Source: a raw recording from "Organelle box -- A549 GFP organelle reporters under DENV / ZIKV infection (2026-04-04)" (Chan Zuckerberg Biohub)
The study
Live A549 human lung adenocarcinoma cells, each well carrying one GFP-tagged organelle marker, were imaged in 3D every 6 h on a spinning-disk confocal, either uninfected or with Dengue or Zika virus. The collection allows organelles to be compared across conditions.

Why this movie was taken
It is one of 18 Dengue fields (wells B2 and B5) with the Golgi marker; this one is from well B5. Nobody chose it for what it shows. Left: GFP-tagged GOLGA2, which marks the Golgi apparatus, as the archive's maximum projection, which may not span the cells' whole depth; it is reduced in size and shown with gamma 0.7, and the brightest parts can saturate. Right: label-free phase reconstructed from brightfield, one plane of the same field. Scale 0.352 µm per pixel. Five frames, at 0, 6, 12, 18 and 24 h after the first; filming began a few hours after virus was added, exact delay and dose not given. No channel reports which cells are infected. Cells can move, divide or detach unseen between frames. Contrast is fixed; bleaching, drift and focus are uncorrected. Fields of one well may overlap and are not independent replicates.

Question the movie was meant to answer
Do the Golgi marker and the cells' appearance change over 24 h in a Dengue-exposed well, and does this differ from uninfected or Zika wells?

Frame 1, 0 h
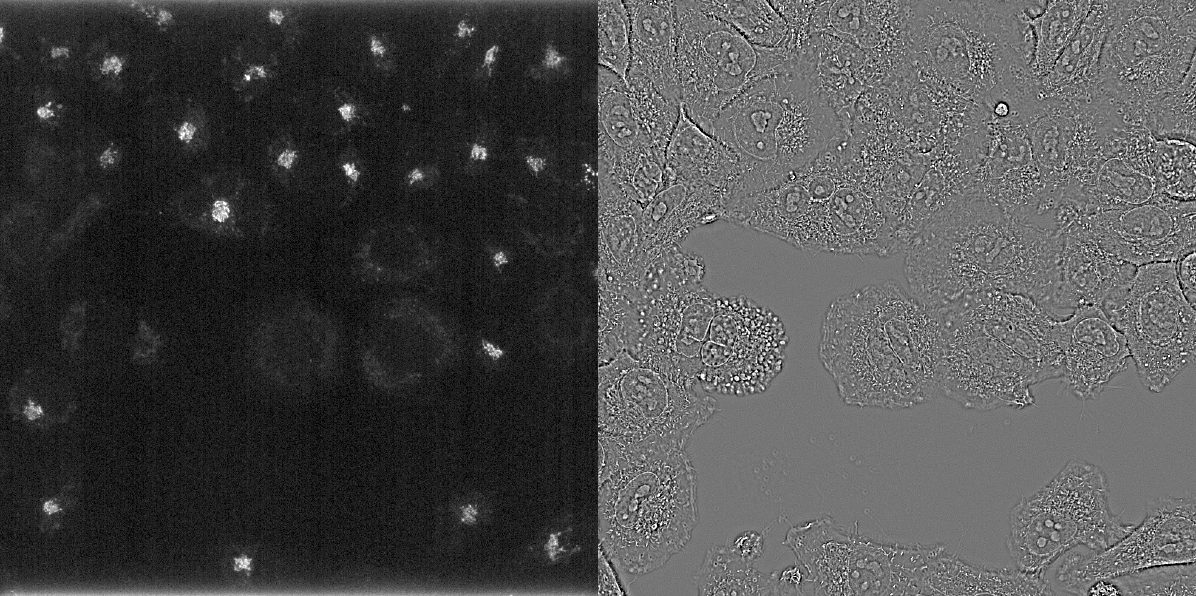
The subject is a sheet of A549 lung epithelial cells and their Golgi. GOLGA2 (GM130) is a matrix protein on the cis face, where it helps tether vesicles arriving from the ER. In interphase, microtubules and dynein gather the stacks into a ribbon near the centrosome. Dengue is known to replicate on ER membranes, bud into the ER lumen and mature through the Golgi, where furin cleaves prM. The experiment therefore asks whether infection, or the cell's response to it, alters this organelle.

Most cells still keep a compact, juxtanuclear Golgi, and the close-up resolves its interwoven elements, so the secretory centre looks organised a few hours after exposure. The cells are mostly flat and spread, with clear nuclei and nucleoli, around an open gap covering about a fifth of the field. They already differ, though: three large neighbouring cells at or near the gap show only a faint perinuclear haze of marker, and a cell packed with coarse vesicles at the gap edge has a dim, ragged patch. An uninfected well filmed alongside also holds large hazy cells and vesicle-packed cells at this time, so neither is a sign of Dengue; low tag expression most simply explains the haze. Nothing here identifies infected cells, so this frame is best treated as a mixed baseline.

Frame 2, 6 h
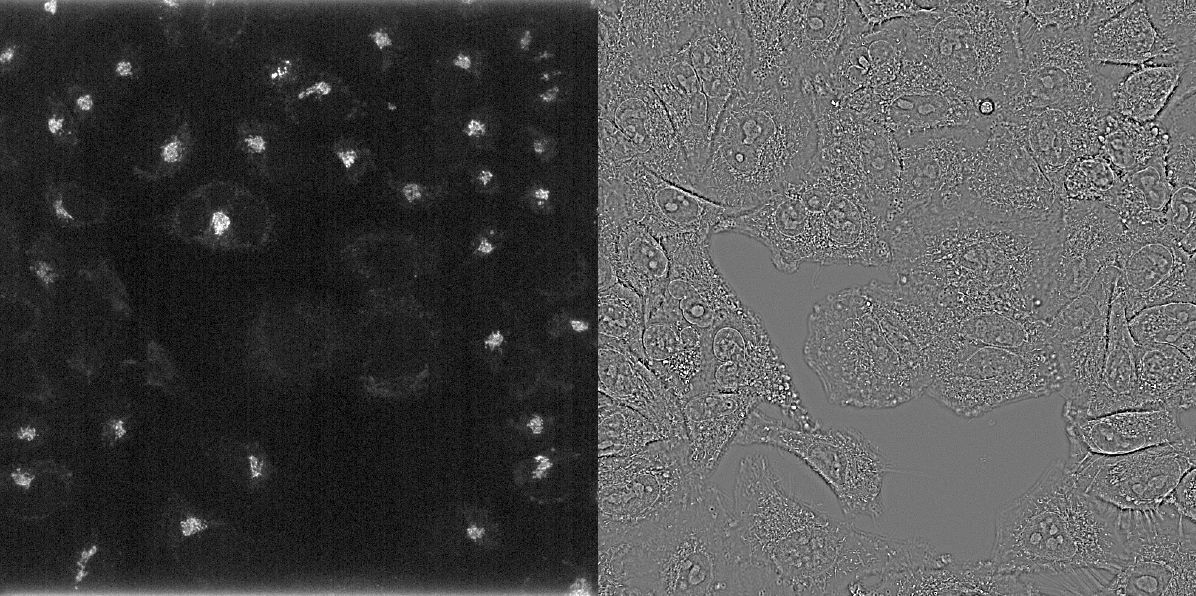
The cells are closing the gap, which has shrunk from about a fifth to a tenth of the field, while most keep their Golgi gathered into one compact centre. The left-hand margin has advanced, and one cell extends into the space with a compact Golgi still intact. Migration and spreading probably drive this, since cell-sized advances occurred within 6 h, although unseen divisions may contribute.

The binucleate cell at the upper margin, which also carries a small third nucleus, holds a single dense Golgi between its two large nuclei. In the upper part of the field, one Golgi is stretched into a tail, and a cell with a deeply lobed nucleus has its Golgi in coarse, bright pieces. A similarly coarse one was already present there at 0 h, so this does not establish progressive dispersal. Toward the right, one cell carries rounded blebs around its edge and its neighbour has shrunk, yet both keep a compact Golgi.

The three large, hazy cells remain spread and faint, so a brief mitotic disassembly is unlikely and stable low expression fits. The coarse-vesicle cell has probably stretched along the margin, keeping its paired nuclei and dim patch, so stress has not made it detach. No Dengue-specific effect is evident.

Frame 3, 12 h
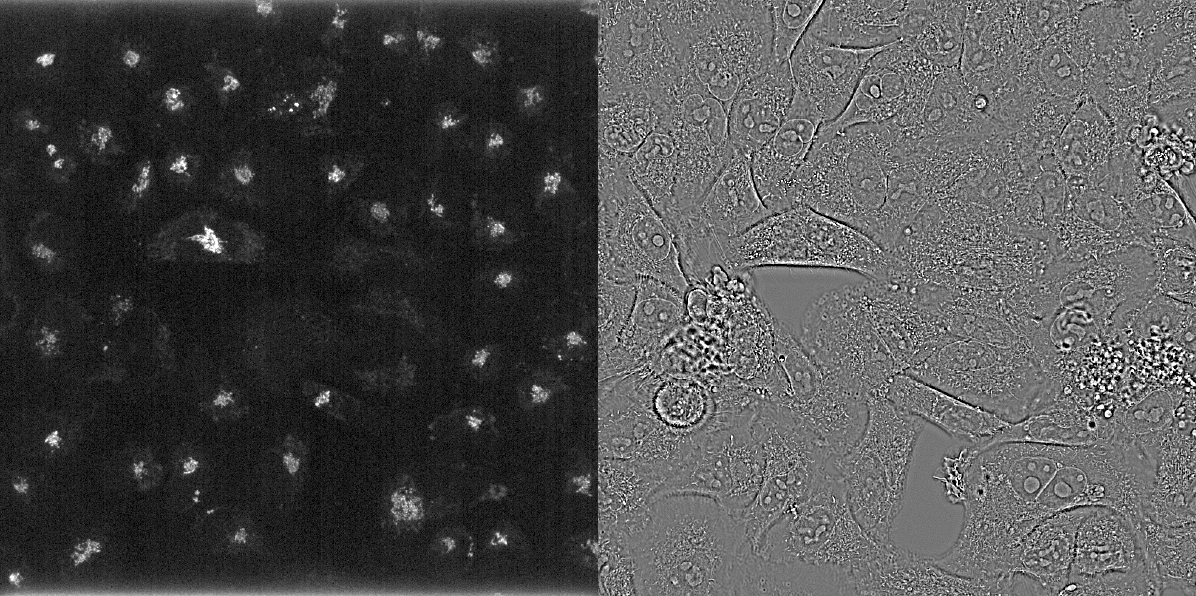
The sheet has nearly sealed its gap, leaving two small openings that cover about 3% of the field, while some cells now appear to be dying. The binucleate cell borders one opening with a taut, smooth edge, probably under actomyosin tension, and its Golgi has changed from a rounded mass to an angular, drawn-out one, so cell shape alone may remodel this organelle.

Clusters of blebbed, vesicle-filled material lie at the left margin and among the right-hand cells. The coarse-vesicle cell has probably survived: beside the left cluster, at the edge of the opening, a granular cell has the same paired nuclei and faint patch of marker. The cluster may be a dying neighbour or drifted debris. A rounded cell beside it lacks a bright Golgi; mitosis, death or low expression would all fit.

Near the top, the cell with the lobed nucleus has changed most: its coarse Golgi is now separate bright spots. Its nuclear envelope and nucleolus remain visible and it is still spread, so neither mitosis nor overt death explains the dispersal. Its neighbour's Golgi is looser. Most others remain juxtanuclear, though several look more open. Infection, stress, motility or cell cycle could contribute, and this frame alone cannot single one out.

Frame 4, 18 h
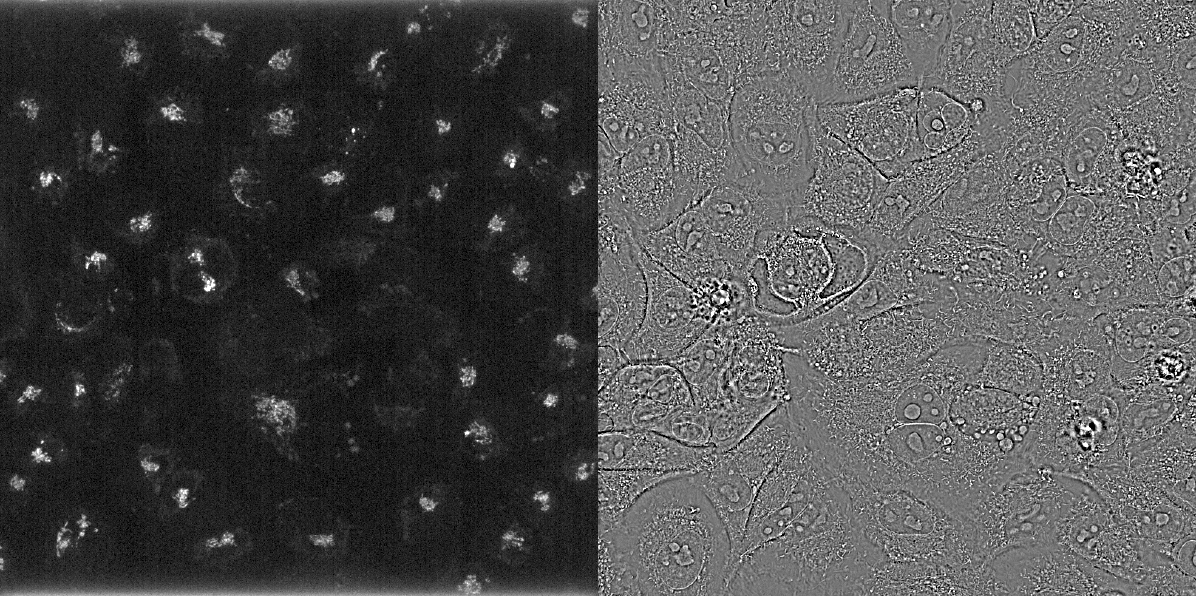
The sheet has now closed both remaining openings. A large binucleate cell beside the lower opening appears to have moved about 50 µm, into and across it, with a thin, smooth lamella probably spread ahead. Its broad, loose Golgi lay on the gap-facing side of its nuclei and still lies on the leading side, the front orientation known from other migrating cells.

The upper binucleate cell, if it is the same one, has lost its taut edge and shrunk from about 50 to 23 µm across, leaving crescent-shaped spaces between itself and its neighbours, and its single Golgi now forms two bright clumps. Retraction on several sides suggests early damage, though released edge tension could contribute. The lobed-nucleus cell near the top has also contracted; its Golgi, scattered 6 h ago, is now only a few dots, so here dispersal came before shrinkage.

Near the former rounded cell, two compact Golgi lie where no bright marker was seen, favouring mitosis and reassembly, although neighbours could have moved in. Two other Golgi now curve as thin arcs along nuclei, at least one probably unwound from a compact mass.

The earlier dead-looking clusters have shrunk to dense remnants without a wider loss of cells. Most Golgi remain juxtanuclear, though more are open or in pieces than at 12 h.

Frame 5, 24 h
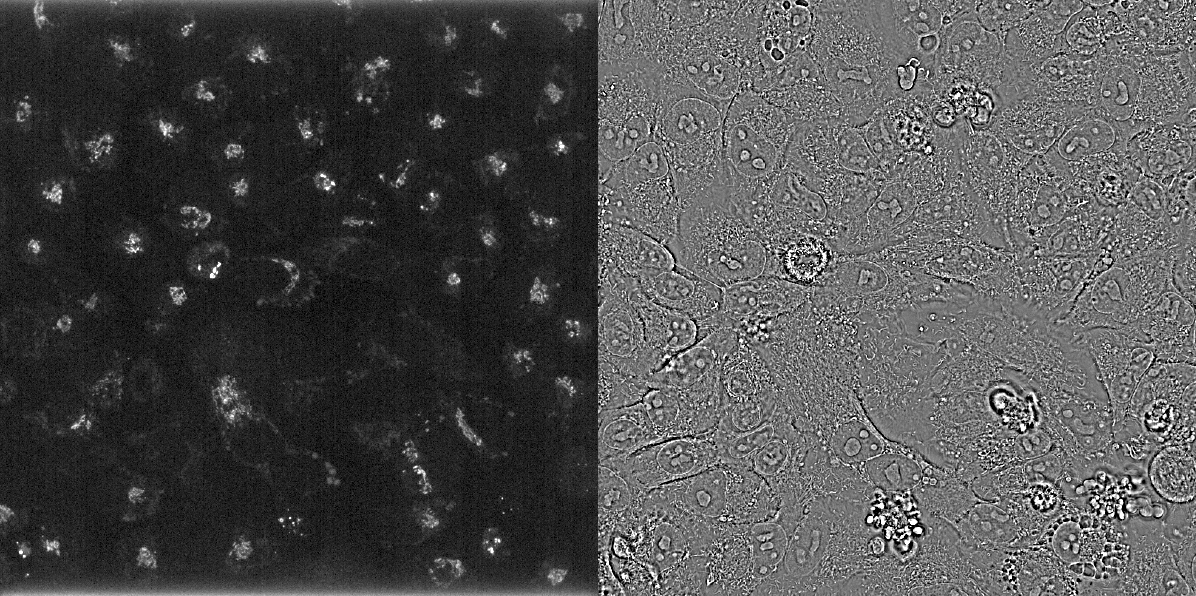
Cell death now appears to be spreading through the sheet, and many surviving cells have a looser or broken Golgi. Blebbed or vesicle-filled bodies are more numerous than at 18 h, including two where the contracted cells of the upper field had been. One of those was the lobed-nucleus cell, so its Golgi had probably scattered about 12 h before it died. The compact, formerly binucleate cell has probably become the small, granular round cell, now about 15 µm across, its Golgi a few dense, separate pieces; its continued shrinkage favours damage. In the lower field, one blebbed body coincides with scattered GOLGA2 dots. In other apoptotic cells, caspases cleave golgins and the Golgi is disassembled [PMC4635215], a likely mechanism here.

A different injury appears at the lower right: at least one cell with an intact nucleus is filled with large, clear vacuoles, and its Golgi lies among them in clumps. Swollen ER or endosomes could produce this. In Zika-infected cells, ER-derived vacuoles precede a paraptosis-like death [PMC9555206], but the vacuoles' origin is untested here.

Other living cells vary: one Golgi curves around a nucleus, others are elongated, and the large cell's loose Golgi trails thin extensions beside its nuclei, probably reflecting shape and movement. Most remain juxtanuclear. A smooth round cell at the right may be mitotic.

No such wave of blebbed bodies appears by 24 h in two uninfected fields filmed alongside, so imaging alone is an unlikely cause. Dengue is the stronger candidate, though no channel shows which cells are infected.

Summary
A549 cells gather their Golgi stacks, held partly by GOLGA2 tethering, into a centre beside the nucleus, and this centre shifts as cells spread, divide or die. At 0 h most cells had a compact Golgi around a gap covering about 21% of the field, while three large cells showed only faint haze. The gap fell to about 10% at 6 h and 3% at 12 h, and was closed by 18 h, probably mainly by migration and spreading. From 12 h the Golgi became progressively more open: the median share of each Golgi's convex outline filled by marker fell from 0.87 to 0.80, and clearly open or broken Golgi rose from about 4% to 35%. Most still stayed juxtanuclear. Dead-looking clusters appeared at 12 h, the first ones shrank by 18 h, and bodies were most numerous at 24 h, when vacuole-filled cells also appeared. A cell with a lobed nucleus went from a coarse Golgi (6 h) to scattered spots (12 h), contracted (18 h) and was probably one of the dead bodies at 24 h. The upper binucleate cell shrank from about 50 to 15 µm between 12 and 24 h as its single Golgi became two clumps, then a few pieces. Golgi breakdown therefore accompanied death in some cells and came before it in at least one.

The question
Yes, both change, and the changes differ from uninfected wells but not clearly from Zika. The same measurements were made on three Dengue fields (wells B5 and B2), two uninfected fields (B4 and B1) and one Zika field (B6). By 24 h, high-contrast, dead-looking material covered about 2 to 4% of the Dengue and Zika fields but less than 0.1% of the uninfected ones. Median Golgi filling fell from 0.86–0.89 to 0.76–0.80 with Dengue and from 0.89 to 0.74 with Zika, but was 0.86–0.90 at the start and 0.89–0.90 at the end in uninfected wells. Open or broken Golgi reached about 35% with Dengue and 41% with Zika, against 4 to 6% uninfected. Foamy, vacuole-filled cells appeared in all three Dengue fields at 24 h; uninfected cells showed only small groups of vacuoles. Gap closure is not specific, since uninfected gaps also shrank, from over 40% to below 10%. These results fit published GM130 dispersal in Dengue- and Zika-infected cells of other types [PMC8648732]. Limits remain: few wells, one Zika field, uninfected fields that began sparser, so crowding may contribute, and no infection label. Dengue exposure is the likely cause at field level, but not provable for any one cell. Marker brightness cannot be interpreted, because bleaching and focus are uncorrected.

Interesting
1. In the lobed-nucleus cell the Golgi scattered by 12 h, while the cell was still spread with an intact nucleus, before contraction at 18 h and probable death by 24 h. Golgi disassembly may thus be an early step, perhaps a Golgi stress response, rather than only a product of dying. I am fairly confident of the order in this one cell, not of its generality or of infection; filming every few minutes with a caspase reporter and viral antigen would test it.

2. Two large binucleate cells each appear to hold one connected Golgi, between the nuclei (0 to 12 h) or on their leading side (12 to 18 h). Their centrosomes may be clustered into one microtubule centre. The lower cell's Golgi already had a short tail at 18 h and longer thin extensions beside its nuclei at 24 h, after closure; beads at their end coincide with refractile vesicles and may not be Golgi. Centrosome and microtubule labelling, with photobleaching recovery for continuity, would help.

3. Large, spread cells at the gap kept only a faint haze of GOLGA2. Such cells occur in an uninfected well too and persist there for 24 h, so low tag expression is likeliest and infection is not needed. Staining endogenous GM130 and a second Golgi protein would confirm it.

